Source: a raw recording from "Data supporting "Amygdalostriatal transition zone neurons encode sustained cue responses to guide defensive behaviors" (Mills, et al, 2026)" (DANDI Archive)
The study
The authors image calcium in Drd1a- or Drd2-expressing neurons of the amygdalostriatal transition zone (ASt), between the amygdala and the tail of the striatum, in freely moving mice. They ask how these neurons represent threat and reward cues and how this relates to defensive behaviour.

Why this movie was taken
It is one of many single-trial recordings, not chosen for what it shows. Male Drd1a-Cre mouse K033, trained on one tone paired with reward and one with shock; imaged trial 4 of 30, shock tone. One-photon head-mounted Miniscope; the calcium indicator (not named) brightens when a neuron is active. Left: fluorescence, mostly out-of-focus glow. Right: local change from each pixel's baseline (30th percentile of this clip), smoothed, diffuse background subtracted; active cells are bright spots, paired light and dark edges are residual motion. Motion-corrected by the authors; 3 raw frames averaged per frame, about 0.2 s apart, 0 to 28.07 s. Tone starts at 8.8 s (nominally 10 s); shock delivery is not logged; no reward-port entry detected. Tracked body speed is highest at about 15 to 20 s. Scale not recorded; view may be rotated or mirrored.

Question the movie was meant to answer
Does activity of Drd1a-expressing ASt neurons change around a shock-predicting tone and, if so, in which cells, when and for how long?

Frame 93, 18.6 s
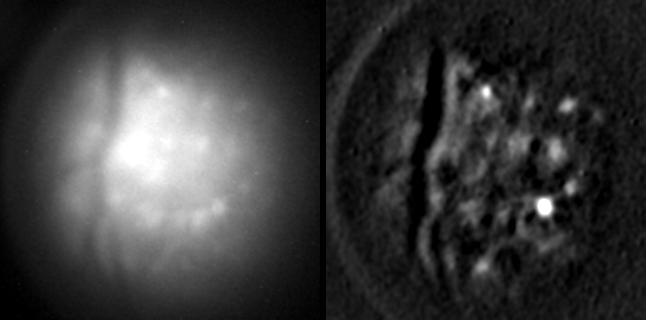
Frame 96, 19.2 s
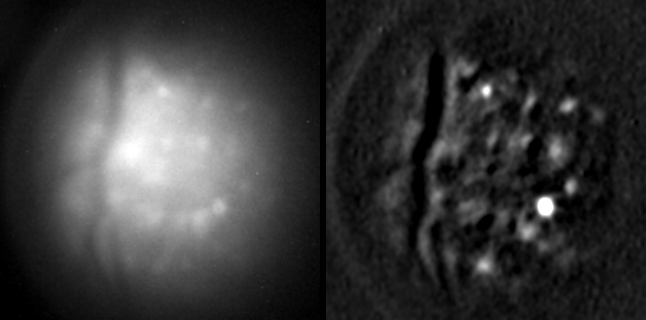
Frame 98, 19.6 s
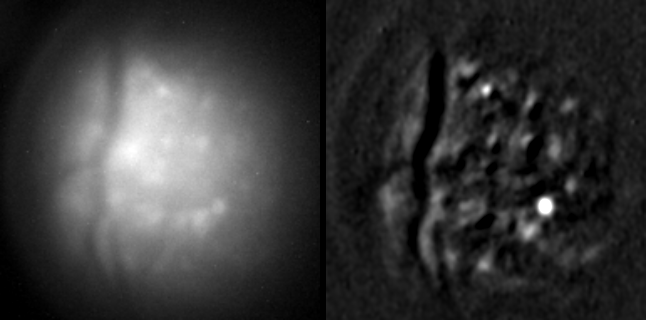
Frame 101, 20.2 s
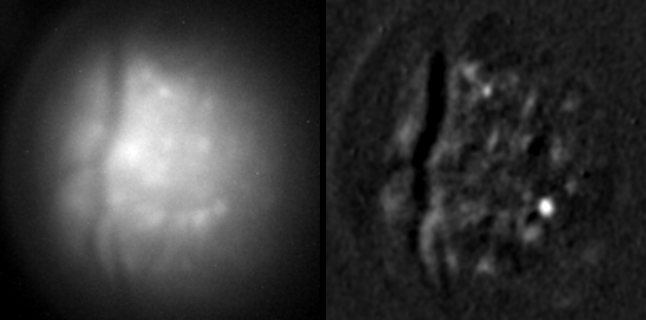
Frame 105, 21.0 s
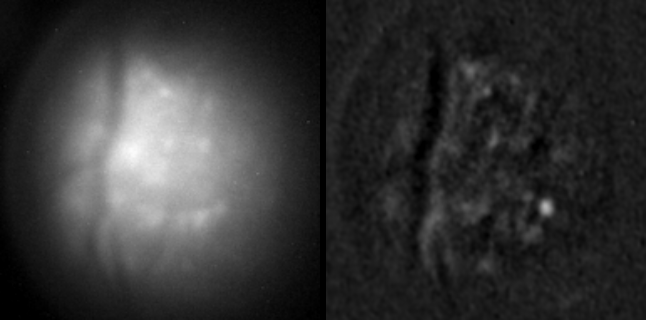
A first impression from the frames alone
Abrupt population volley about 9.8 s after tone onset, dominated by one neuron. Within one 0.2 s frame the field-wide glow rises about 11% and at least six resolved somata jump. One soma of the lower group rises about ninefold, then decays smoothly in place until about 23 s. The preceding 3 s of running gave no such jump, and the tissue shift is a small fraction of a soma. Inference: a shared excitatory input, most simply shock or its expected time. A dash occurs in the same moments and shock is not logged. The steep inequality between cells is the least explained part, because a common input alone would not predict one cell so far above its neighbours.

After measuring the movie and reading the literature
Amygdala-edge tissue flashes near expected shock time
Near the end of a shock-warning tone, the imaged tissue brightened suddenly in 3 of 4 shock-trained mice and in 0 of 2 control mice, but individual cells clearly fired together in only one of them; a foot shock is the likely cause, although the recordings do not log when shocks came.

What cannot be tested comes first. Shock times are not logged, no omission trial or second trial of this mouse was available, and speed is binned too coarsely to order movement and glow. So the cause is inferred.

What is seen: 9.8 s into the shock tone the field brightens 11.4% within one 0.2 s frame and decays over about 3 s. Unlit corners stay flat, which rules out a lamp step. One soma goes from 96 to 126 raw units and decays in place with a time constant near 1.4 s. Of 37 sites chosen blind to the event, 7 rise beyond their own usual range and 4 fall; no other window of the clip has more than 5 rising. Measured tissue shift does not explain the main somata, but it does explain several weaker edges. Averaging three raw frames could make spread-out onsets look simultaneous, and defocused neuropil could supply much of the glow.

Repeats: the glow jump occurs in 3 of 4 shock-trained mice, counting this one, at tone +9.5 to +9.8 s, and in 0 of 2 unpaired mice. The fourth trained mouse flickers too much to judge. The cell-level volley does not repeat: in K035, 1 of 40 sites rises, no more than in controls (1 and 2 of 40), and the remaining two trained mice were not testable. That test removes shared glow, so it speaks only to cell-specific excess. The wider claim is therefore about tissue glow, and the multi-cell volley belongs to this trial.

Explanation: foot shock at the end of a 10 s tone, about 80%. Movement and expectation remain. Fast movement elsewhere gave steps below 1%, but not at the same speed in the same mouse. The step slightly precedes the nominal 10 s, which slightly favours expectation or an imprecise tone clock.

The steep inequality is real, about threefold over the second cell, but ordinary in size. Lone events with ratios from 3 to 11 occur at other times in all four movies tested. Central tissue is clipped during the event, so the ranking is incomplete. The dominant cell had also doubled during the preceding run, which the first reader missed.

Known work: the source paper reports heterogeneous shock responses of Drd1a cells here, and its cue heatmaps probably include this moment (legend only). Nearest is PMC9897731, where 45 of 163 D1R cells in the adjacent ventral tail striatum responded robustly to shock after a tone. Nothing here is established as new. Whether one cell leads on every trial is the one open question, and one trial cannot answer it.

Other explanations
1. Movement signal (about 8%). For: coincides with the fastest movement (570 px/s); tissue shift jumps in the same frame; the dominant cell was active during the run. Against: bins of 540 and 449 px/s in K010 gave at most 0.51%, and 433 px/s in 6921 gave 0.41%. But those comparisons are across mice or slower than 570-777 px/s; a speed-matched dash without shock in the same mouse was not available.
2. Expectation of shock or tone offset without shock (about 8%). For: the step precedes the nominal 10 s by 0.1-0.5 s. Against: abrupt step and simultaneous burst of movement. Needs omission trials.
3. Optical, splice or motion artefact for the whole event (about 4%). Against: flat corners, smooth decay, in-place soma, shift simulation. For some weaker edge peaks, motion is the answer.
4. A specialised or privileged cell: not excluded and not supported; one trial.

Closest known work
PMC9897731 (opened), nearest: miniscope imaging in Drd1a-Cre mice, ventral tail striatum beside the amygdala; 45 of 163 D1R+ neurons gave robust responses to a 1 s shock after the tone block, and tone, movement and shock responses partly overlapped. Same: cell class, method, timing, mixed responders. Differs: region label, GCaMP6m, averaged rather than single-trial, logged shocks. Left as new: nothing established; only one trial's cell ranking.
PMC13592531 (opened): same region and cells; unpredicted-shock responses; no statement on this trial's inequality.
PMC11723578 (opened): central amygdala GABA neurons, 165 of 519 shock-excited, 105 inhibited; neighbouring structure.
PMC10952267, PMC8446347 (openings only): skewed neuronal activity in general; leads, not tests.

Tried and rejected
Lamp step (corners flat). Motion as source of the main somata. Movement alone, with the limits above. Unregistered local step: largest at +9.7 s here, but at +11.2 s in K035, +14.3 and +7.0 s in controls, where motion and spontaneous events dominate; replaced by registered traces. The whole-field peak test found 0 peaks in K035 and K010 but was insensitive there (chance 95th percentile 7.2 and 13.4), so I ran a per-site test that does detect the main event (7 of 37); it gave 1 of 40 in K035, 1 of 40 in K010, 2 of 40 in K054. It removes shared glow, so a uniform rise of all cells would be missed. In 6921, 61 peaks above threshold were not counted (sensor stripes). In 6865, flicker regressed on border rows (r = 0.998) leaves 0.5-1.0% against sd 0.44; not counted.
Earlier draft error corrected: lone events in the unpaired mouse cannot be called shock-free, since unpaired mice also receive shocks and none is logged.
Processing: 3 raw frames are averaged, so latencies below 0.2 s are lost and 'simultaneous' means within one frame; the right panel's 3-frame smoothing makes the event appear early in frame 92 and its clipping (frames 93-102) hides amplitude, so numbers come from the left panel. One-photon out-of-focus light can turn neuropil or deep activity into shared glow.

